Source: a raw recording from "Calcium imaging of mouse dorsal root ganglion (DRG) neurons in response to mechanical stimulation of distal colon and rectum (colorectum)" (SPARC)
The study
The authors stimulate the distal colon and rectum (colorectum) mechanically and chemically and image sensory neurons in thoracolumbar and lumbosacral DRGs, to characterise colorectal afferents and map where they lie.

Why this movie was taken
It is one of many routine recordings, not chosen for its content. It shows the L1 DRG of a female mouse (18.2 weeks, saline group), live ex vivo and still connected to the colorectum. VGLUT2 sensory neurons express GCaMP6f, brighter when calcium rises. The stimulus, read from the file name, is probably graded distension (steps from 15 to 60 mmHg); onset times are not recorded. Top panel: widefield fluorescence, reduced in size. Bottom panel: the same field aligned, showing each spot's rise over baseline relative to its surroundings (black none, white 4%), lightly smoothed. It hides field-wide changes; focus shifts, movement or debris can light it up, and rings or crescents are probably dust. 175 frames cover about 35 s (timed from this mouse's other recordings); one in 12 of 2100 was kept, so brief events can be missed. Scale not recorded.

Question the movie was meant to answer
Do any neurons in this ganglion change their calcium signal during the recording, and if so, where and when?

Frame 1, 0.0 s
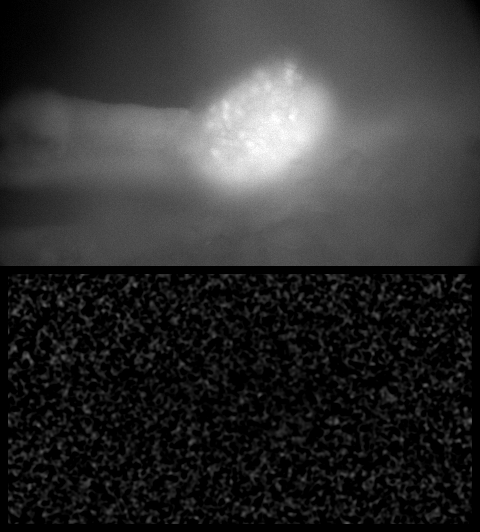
The L1 ganglion is at rest as recording starts: no neuron stands out above its baseline. It is the bright oval body, packed with round sensory somata. Those along its upper and left margins are resolved one by one, while the rest merge into a haze of deeper, out-of-focus cells. A thick, dimmer trunk, either nerve or root, joins one end, and a fainter band leaves the other, as expected for a ganglion whose axons run both to the periphery and to the spinal cord.

Each DRG neuron has one axon that splits into these two branches. Colorectal afferents at this level are known to reach the gut mainly through the lumbar splanchnic nerves. Stretching the gut wall depolarises their endings, and spikes that invade the soma open voltage-gated calcium channels, so GCaMP6f brightens. Probable graded distension would therefore test which somata respond and at what pressure. Because colorectal afferents are a small minority of DRG neurons, I would expect scattered single cells rather than a ganglion-wide response.

The brighter somata now probably differ in GCaMP6f content, resting calcium or depth, so brightness alone does not mark activity. The rise map shows only fine speckle, with no soma-sized spot over the ganglion.

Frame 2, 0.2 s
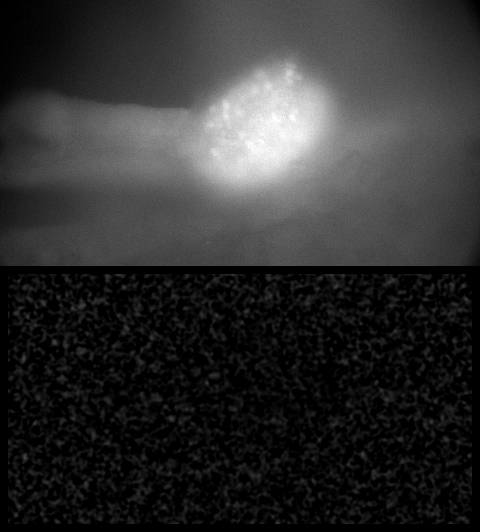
The L1 neurons stay at rest over this fifth of a second: no soma rises above its baseline, and the same somata along the upper and left margins keep the same relative brightness. The rise map holds only fine speckle, slightly weaker than before and no stronger over the ganglion than over the cell-free surroundings, so it is noise rather than calcium entry.

The interval is long enough to catch the start of a response, since GCaMP6f in other neurons brightens within roughly a tenth of a second of a spike burst. The quiet therefore suggests that no resolved neuron began firing strongly, probably because distension has not started or its pressure is still below threshold. A single spike could still go unseen, as could a response in the deeper cells, whose light is spread through the haze.

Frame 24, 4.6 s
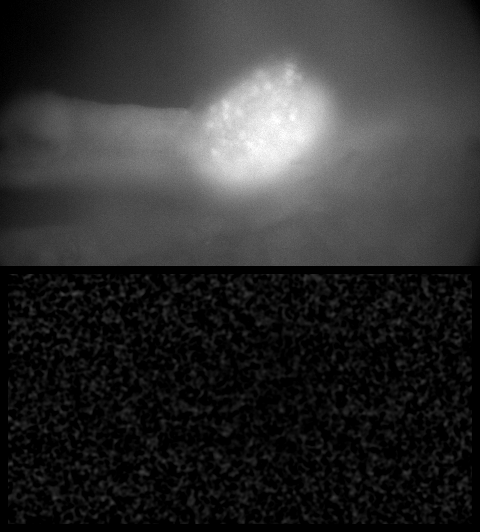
One L1 neuron probably begins to fire near the end of this interval, while every other soma stays at rest. Up to about 3.3 s nothing rises and the rise map is shifting speckle, fainter over the bright ganglion because bright tissue gives proportionally less noise. From about 3.6 s a soma-sized place on the lower side, near the thick trunk, averages some 0.7% above its earlier level. That is barely above the noise in any one sample, but it recurs at the same position.

A spike that invades a soma opens calcium channels for milliseconds, so a signal that builds over a second suggests repeated spikes adding calcium faster than it is cleared. The cell lies where somata merge into haze, so light from its neighbours probably dilutes its change. The tissue hardly moves here, which makes a shifted cell edge an unlikely cause.

The resolved cells along the upper and left margins keep their relative brightness. The response is therefore confined to one neuron, as expected from a sparse afferent population, but its cause is not shown. It could be input from a stretched gut, from another organ or from spontaneous firing.

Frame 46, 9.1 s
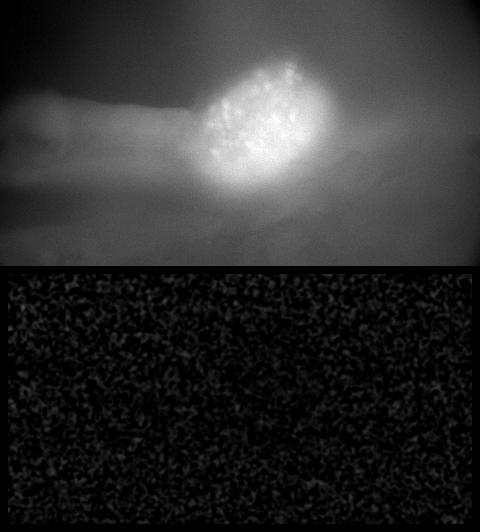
The neuron on the lower side, near the thick trunk, stays active through this interval. Its calcium signal climbs to a peak at about 5.8 s, then holds at a lower level. The spot stands out from the speckle only in some samples, clearest at 5.8 s, but its average from 4.8 to 9.1 s is about 1% above rest. No other place in the ganglion shows a comparable maintained rise.

In DRG somata imaged with this indicator, one spike usually adds more than 3% and the signal returns to rest within 1–2 s (PMC6513768). A rise held for over 4 s therefore needs repeated spikes, and its small size here probably means that the cell is out of focus and diluted by haze. In two other recordings of this ganglion the same place brightens by roughly 2–6%, following the tissue where the ganglion sits slightly differently. That makes a neuron much more likely than noise or dust.

The early peak followed by a lower level would suit an adapting afferent, but ongoing discharge unrelated to the gut could look the same. The resolved somata along the upper and left margins remain at rest.

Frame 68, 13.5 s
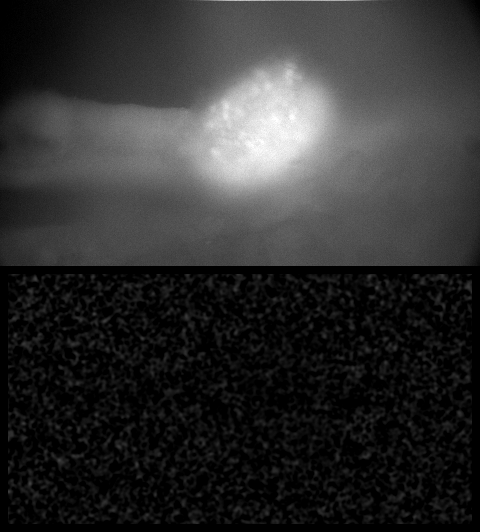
The lower-side neuron keeps firing, probably with a second short burst, and then winds down. Its signal is still about 0.6% above rest around 9.5 s, rises again near 10.5 s, when the compact spot is distinct, and falls slowly afterwards, averaging about 0.6% between 12.1 and 13.5 s. Single samples such as 9.9 and 11.3 s lose the spot in speckle, but the average stays raised, so this is one prolonged episode with two peaks rather than isolated flickers.

A fresh burst on a lingering rise suggests calcium entry renewed before earlier calcium was cleared. The slow fall is longer than the 1–2 s recovery known after a spike in these somata (PMC6513768), so firing probably thins out rather than stopping at once. A second push of gut pressure could cause the renewed burst, but the frames do not show one, and irregular ongoing firing would also fit.

The other somata stay at rest and keep their relative brightness and sharpness. More than 13 s in, one neuron has shown a maintained response, with no sign of recruitment of its neighbours.

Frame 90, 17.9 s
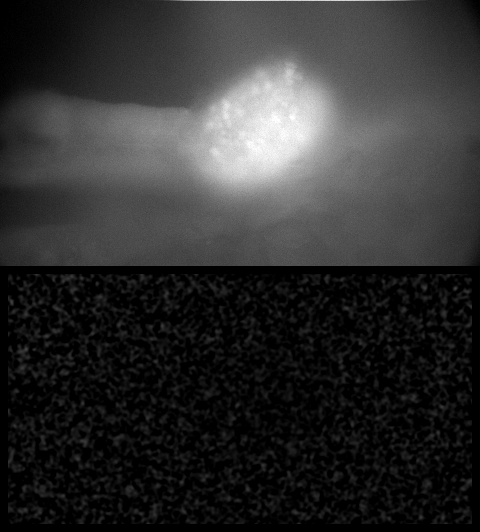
The lower-side neuron returns to rest. Its calcium signal falls to near baseline by about 14–15 s and stays there to 17.9 s, ending an episode that lasted roughly ten seconds. Pumps and exchangers clear calcium from a DRG soma within a second or two once spikes stop, so firing has probably ceased or become too sparse to detect.

No other soma rises and holds above baseline. The resolved cells keep their relative brightness and are about as sharp as before, so a loss of focus is unlikely to be hiding a strong response among them. The rise map is shifting speckle, strongest over the dim trunk and cell-free surroundings, where few photons make noise proportionally larger.

Return to rest could mean that the stretch ended, that the ending adapted to a held stretch, or that an ongoing discharge paused. Splanchnic muscular afferents are known to adapt faster to maintained distension than pelvic ones (PMC6288476), so adaptation is plausible if the cell supplies the gut. Other work also finds high-threshold colorectal afferents, so later pressure steps could still recruit other cells.

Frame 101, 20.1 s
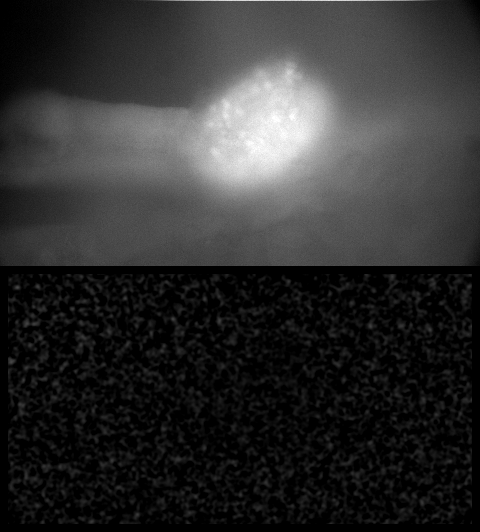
The L1 neurons are quiet from 17.9 to 20.1 s: no soma rises and holds above its baseline, the lower-side neuron stays at rest, and the resolved cells keep their relative brightness and sharpness. The rise map is speckle that rearranges from sample to sample, with its largest fluctuations over the dim trunk and tissue-free surroundings rather than over somata.

Silence is informative at this sampling rate. In DRG somata the GCaMP6f signal takes 1–2 s to return to rest after a spike (PMC6513768), so even a short discharge in a well-focused cell should span several samples. The visible cells are therefore probably not firing, rather than firing between samples. Out-of-focus cells could still fire sparsely without showing.

The ganglion itself begins to creep very slightly from about 17.5 s. Gut pressure pulling on the attached nerve could do this, but so could slow settling or bath flow, so the creep alone does not show that the colorectum is being stretched.

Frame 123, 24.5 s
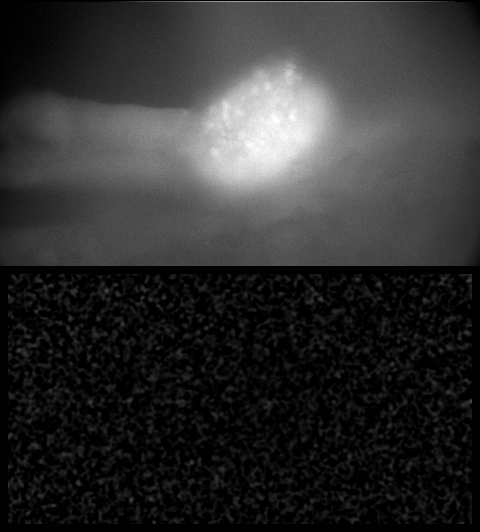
The L1 neurons remain quiet from 20.1 to 24.5 s. No soma brightens and stays bright, the rise map is shifting speckle with no soma-sized spot over the ganglion, and the lower-side neuron stays at rest. The resolved somata are as sharp at 24.5 s as at 20.1 s, so focus is unlikely to be hiding a strong response.

About 70% of the recording has now passed with one active neuron. Such sparseness fits the anatomy: in lumbosacral ganglia, only about 3% of VGLUT2 neurons were traced to the colorectum (PMC6513768), and only part of this ganglion is in focus, so other cells supplying the gut may lie in the haze. Silence in the visible cells therefore does not show that they are the only candidates, or that distension has failed to excite the endings.

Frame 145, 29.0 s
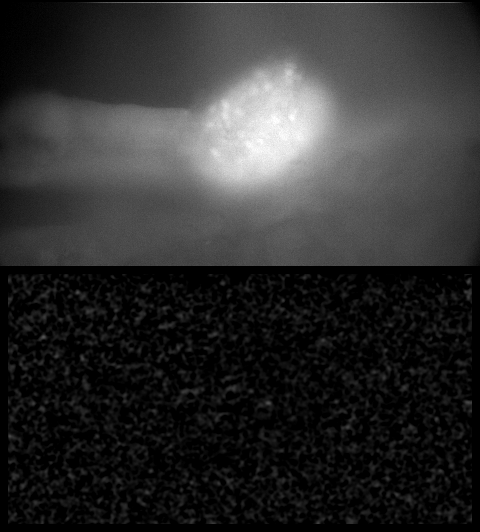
The L1 neurons show no clear calcium response from 24.5 to 29.0 s: no resolved soma brightens and stays bright, and the lower-side neuron stays at rest. What changes is the tissue. The ganglion shifts slightly sideways from about 24.7 s and stays displaced to 29.0 s.

The shift brings up flecks and partial rings at the junction with the thick trunk, the adjoining part of the ganglion and its centre, clear from about 26.6 s. They are crescents rather than filled somata and grow with the displacement. Similar crescents appear at the same camera positions in another recording, where the ganglion sits elsewhere in the field, so they are dust on the optics and not neurons, including the compact fleck near the centre.

The movement may itself report the stimulus. In the other probable distension recording of this ganglion the tissue shifts at about the same time, but not in a recording with fluid flow. A colorectum inflated by a programmed pressure step could tug on the attached nerve. If so, the resolved cells are silent during a late, high step, though I infer that timing only from movement.

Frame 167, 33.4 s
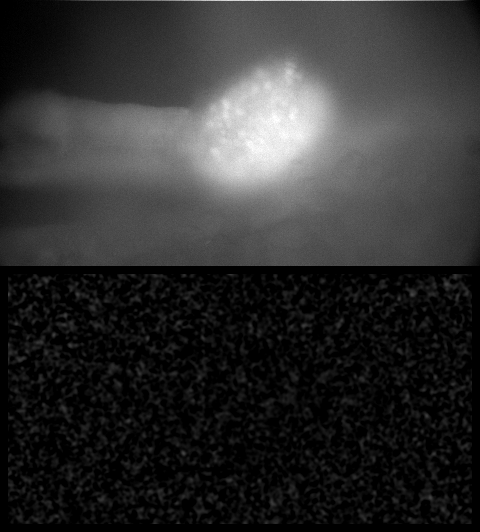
The L1 neurons remain quiet from 29.0 to 33.4 s, with no soma brightening and staying bright and the lower-side neuron at rest. The ganglion moves most of the way back sideways between about 29.4 and 30 s, and the flecks and partial rings, including the one near the centre, fade with it, as expected for dust revealed by movement rather than for several neurons firing.

The other probable distension recording recoils at nearly the same time. This fits release of gut pressure, in which case distension had been running before about 29.5 s and the later frames follow it. That is an inference, since pressure was not recorded.

A faint patch appears at 32.0 s where the ganglion meets the thick trunk, but it is barely above the noise and absent at 31.2 and 32.6 s, so it is not an event. The resolved somata are about as sharp at 33.4 s as at 29.0 s.

Almost all the recording has now been seen, and the only maintained response is the lower-side neuron's early episode. If the movement marks the last pressure steps, they did not strongly drive any resolved cell, though out-of-focus cells could still be missed.

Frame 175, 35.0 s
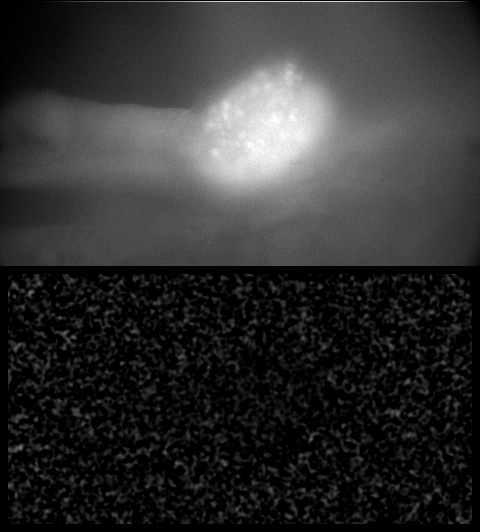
A second L1 neuron fires briefly just before the recording ends. A compact, soma-sized spot is absent at 34.0 s, faint at 34.2 s and clear from 34.4 to 34.8 s. It lies on the side away from the thick trunk, just below the cluster of somata at the upper tip, where cells blur into the haze, which suggests an out-of-focus cell whose signal is diluted. The rise peaks at about 2% near 34.4 s and is falling by 35.0 s, when stronger speckle hides the remainder.

A rise within a few tenths of a second followed by a slower fall is what calcium entry and clearance would give. One spike usually adds more than 3% in a well-focused DRG soma and recovers in 1–2 s (PMC6513768), so one or a few spikes would be enough. Neighbouring cells show no matching change, so movement is unlikely. The same place brightens by roughly 4–15% in two other recordings of this ganglion, so this is very probably a real neuron.

If the tissue recoil near 29.5 s marked pressure release, this discharge comes about 5 s later and would not be a direct response to stretch. Spontaneous firing, gut contraction or input from elsewhere are alternatives. The resolved somata show no maintained rise, and the lower-side neuron stays at rest.

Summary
The L1 ganglion holds the cell bodies of sensory neurons, whose axons run both to the periphery and to the spinal cord. Spikes that invade a soma open calcium channels and brighten GCaMP6f. Two neurons changed visibly; the other resolved somata stayed at rest. A cell on the lower side, near the thick trunk, rose from about 3.6 s, peaked near 5.8 s, rose again near 10.5 s and returned to rest by about 14–15 s, averaging about 1% at its height. A cell below the upper-tip cluster rose at about 34.2 s, peaked near 34.4 s at about 2% and was falling by 35.0 s. From about 15 to 34 s no neuron clearly responded. The ganglion shifted sideways at about 24.7 s and recoiled at 29.4–30 s; the crescents and flecks seen then are dust revealed by movement. Whole-ganglion brightness stayed within about 0.5%.

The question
Yes, two neurons probably changed their calcium signal: the lower-side cell from about 3.6 to 14 s, and the upper-tip cell from about 34.2 s to the end. The first is hard to see in single frames, but its average stands well above every other place in the ganglion compared. Both places also brighten in two other recordings of this ganglion, so both are very probably real neurons. No other resolved soma showed a maintained rise. Neither response can be tied to distension, because pressure was not recorded. Weak responses in out-of-focus cells could be missed.

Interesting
1. The two neurons may not be following the stretch. The tissue shifts and then recoils near 29.5 s in both probable distension recordings but not in a fluid-flow one. If that recoil is pressure release, and four 5-s steps were used as in earlier work by this method (PMC6513768), distension ran from roughly 9.5 to 29.5 s. The lower cell would then start too early and the upper one too late. I am fairly sure the movement is stimulus-linked, less sure of the step times. Logged pressure would settle it.

2. Both neurons are also active in the fluid-flow recording, at other times. They could discharge spontaneously, follow gut contractions or serve another organ. I am confident they recur, unsure of the source. Long recordings without stimulation, local anaesthetic on the splanchnic nerve and retrograde tracer from the colorectum would separate these.

3. The lower cell's signal lasts about ten seconds, although DRG somata recover within 1–2 s of a spike (PMC6513768). Repeated firing that thins out explains this best; slow calcium clearance is less likely, since the upper cell fades within seconds in the fluid-flow recording. All 2100 frames, with the cell in focus, could resolve its spikes.

